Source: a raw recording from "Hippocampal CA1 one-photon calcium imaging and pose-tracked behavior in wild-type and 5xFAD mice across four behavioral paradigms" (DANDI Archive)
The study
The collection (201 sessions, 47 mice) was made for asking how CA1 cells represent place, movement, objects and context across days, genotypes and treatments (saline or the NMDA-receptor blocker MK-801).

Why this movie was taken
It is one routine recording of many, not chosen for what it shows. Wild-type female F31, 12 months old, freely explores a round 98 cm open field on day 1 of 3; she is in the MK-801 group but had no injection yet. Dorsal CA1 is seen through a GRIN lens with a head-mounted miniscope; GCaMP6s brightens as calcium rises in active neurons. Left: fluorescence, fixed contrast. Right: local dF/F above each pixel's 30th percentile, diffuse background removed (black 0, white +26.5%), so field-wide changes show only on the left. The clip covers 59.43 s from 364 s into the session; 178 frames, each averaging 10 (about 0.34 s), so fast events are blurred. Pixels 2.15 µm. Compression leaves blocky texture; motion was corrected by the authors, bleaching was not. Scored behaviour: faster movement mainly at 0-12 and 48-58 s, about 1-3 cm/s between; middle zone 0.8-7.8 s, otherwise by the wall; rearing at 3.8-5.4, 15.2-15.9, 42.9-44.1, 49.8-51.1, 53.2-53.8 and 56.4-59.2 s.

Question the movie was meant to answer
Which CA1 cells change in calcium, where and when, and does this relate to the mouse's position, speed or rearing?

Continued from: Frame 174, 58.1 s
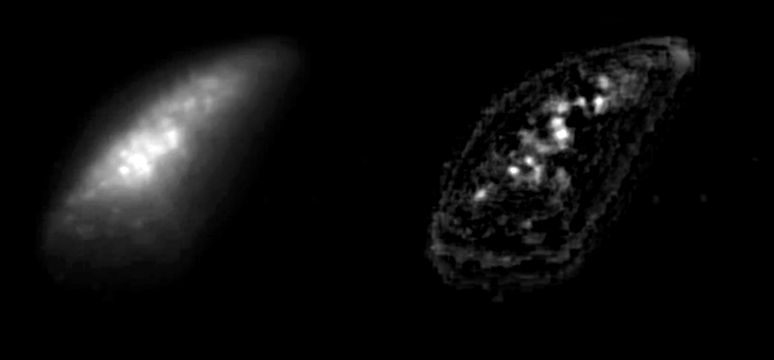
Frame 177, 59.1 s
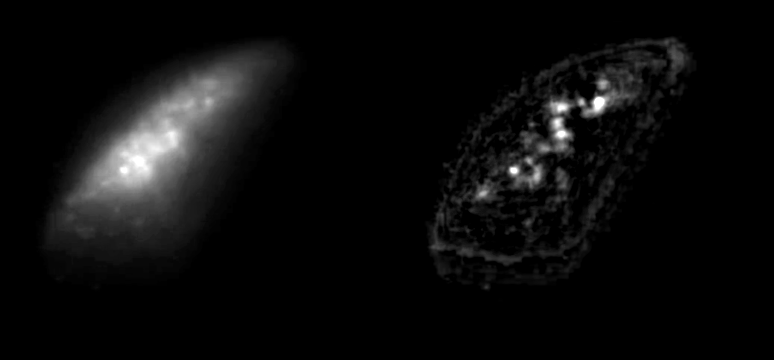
One upper CA1 cell is firing strongly again as the mouse slows after 58 s, still rearing by the wall. Its calcium core widens from 58.1 to 58.8 s and stays at display white, and its raw contrast rises by about two thirds. A short arm beside it strengthens by 58.8 s, perhaps a dendrite or an overlapping neighbour. The source between this cell and the bright pair also gains calcium by 58.8 s and holds.

The bright pair gradually dims, its first cell more, as firing probably thins. In the mid-band, one compact cell, at the site of the early lower soma, stays bright while its close neighbour fades. Diffuse raw fluorescence drops about 5% across the field as the mouse slows, so these gains run against the shared signal and belong to particular cells.

The rear or a location by the wall could drive the upper cell, and speed alone does not explain its rise. Over the clip, small changing groups are active both while the mouse runs and while it is nearly still, but resolved activity is far more extensive and field-wide fluorescence higher around the two faster periods. Single visits and few rears cannot establish tuning.

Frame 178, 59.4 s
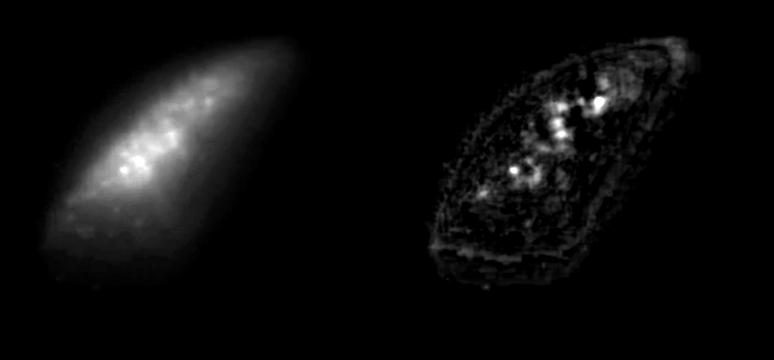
No new CA1 cell is recruited in this last 0.34 s, and the active group persists as the mouse slows and its rear ends at 59.2 s. The upper cell stays near display white with little change in its core, while the short arm beside it weakens slightly. The compact mid-band cell also holds. The source between the upper cell and the bright pair, the pair itself and the patch beside the mid-band dim only a little, about as much as neighbouring frames flicker. That fits slow calcium clearance and GCaMP6s decay, but one step cannot establish a decline.

Persistence just past the rear's end says little about tuning, because indicator decay outlasts this interval and averaging spans the boundary. The clip therefore ends with a few cells still carrying calcium from recent firing. Whether place, rearing or internal drive recruited them would need repeated visits and rears across the full session.

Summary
CA1 pyramidal cells combine CA3 and entorhinal input under local inhibition. When a cell fires bursts, calcium enters and GCaMP6s reports it with a slow decay. In this clip, activity stayed sparse and passed between small groups, on top of a diffuse field-wide signal that followed the mouse's movement.

During the first run (0-12 s), two somata stayed bright while others came and went, two cells lit together during the sprint at about 7 s, and a mid-band group rose at 10.4-11.8 s. Part of that group faded as the mouse slowed, and its core stepped up again at 14-15.1 s. Raw fluorescence shows the long-active cells running down smoothly from about 5-8 s, although the display hid this until later. While the mouse was slow, brief transients passed through other cells (21-39 s), one site firing three times (21, 32 and 38.6 s), before a lull at 41.0 s.

Field-wide fluorescence fell by about a quarter from 10.1 to 41.0 s, rose briefly around the rear at 42.9 s, then climbed by about half from the lull to 58.1 s as running resumed. Separate cells then fired strongly at about 51.4, 53.4, 54.7 and 56.4 s, and several still carried calcium at 59.4 s. The tissue stayed in register to about 1 µm; the changing rim followed the field-wide brightness, not image shift.

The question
The movie answers this partly. It shows which cells changed and when: the two early somata and mid-band group (0-13 s), the slow-period transients (21-39 s) and the later upper and mid-band cells (49-59 s).

Movement has the clearest link. The area more than about 12% above baseline averaged roughly 2,700 µm² in the first 12 s, 180 µm² at 20-47 s and 3,600 µm² after 50 s. Field-wide brightness followed log speed with a lag of 1-2 s (correlation 0.8-0.9), and five other clips of the dataset showed a similar relation (0.6-0.9 at 1 s). This agrees with higher CA1 event rates during running in head-fixed mice (PMC10641898). It is not purely locomotor: brightness also rose before the rear at 42.9 s while the mouse was slow, and single cells fired at rest. Neuropil and out-of-focus cells probably carry much of it; focus or blood-volume changes are not excluded.

Rearing did not start the main events: rears at 3.8 and 15.2 s recruited no broad group, and several late onsets preceded or fell between rears. The upper early cell ignored the middle-zone boundary. With one middle-zone visit and no track shown, place tuning cannot be tested.

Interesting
1. Three sites active in or after the first run light up again in the second: the lower soma (from about 49 s), a source below the late bright cell (from about 55.4 s) and the lower-band cell first seen at 7 s. They could be speed-related or place cells sharing a running state. I am confident of the sites (within about 2-4 µm), but not of the tuning. Test: extract their traces across the session and model speed, position and heading together.

2. Close neighbours took over from one another (about 33-34, 53 and 56-58 s). This could reflect successive place fields, local inhibition or chance. I am confident of the different timing, but not of any interaction. Test: compare lags with shuffled pairs after demixing, then image at cellular resolution while manipulating interneurons.

3. The two early somata decayed almost exponentially, with time constants near 20 s, through running and stillness, far slower than a single burst on GCaMP6s. Slowly declining tonic firing (perhaps an interneuron, since CAG is not pyramidal-specific), slow calcium clearance or a local focus change could explain it. Simple bleaching of the field is unlikely, because field fluorescence ended above its starting level. I am confident of the decay, not of its cause. Test: inspect full-rate traces and recurrence across days, ideally with paired electrophysiology.

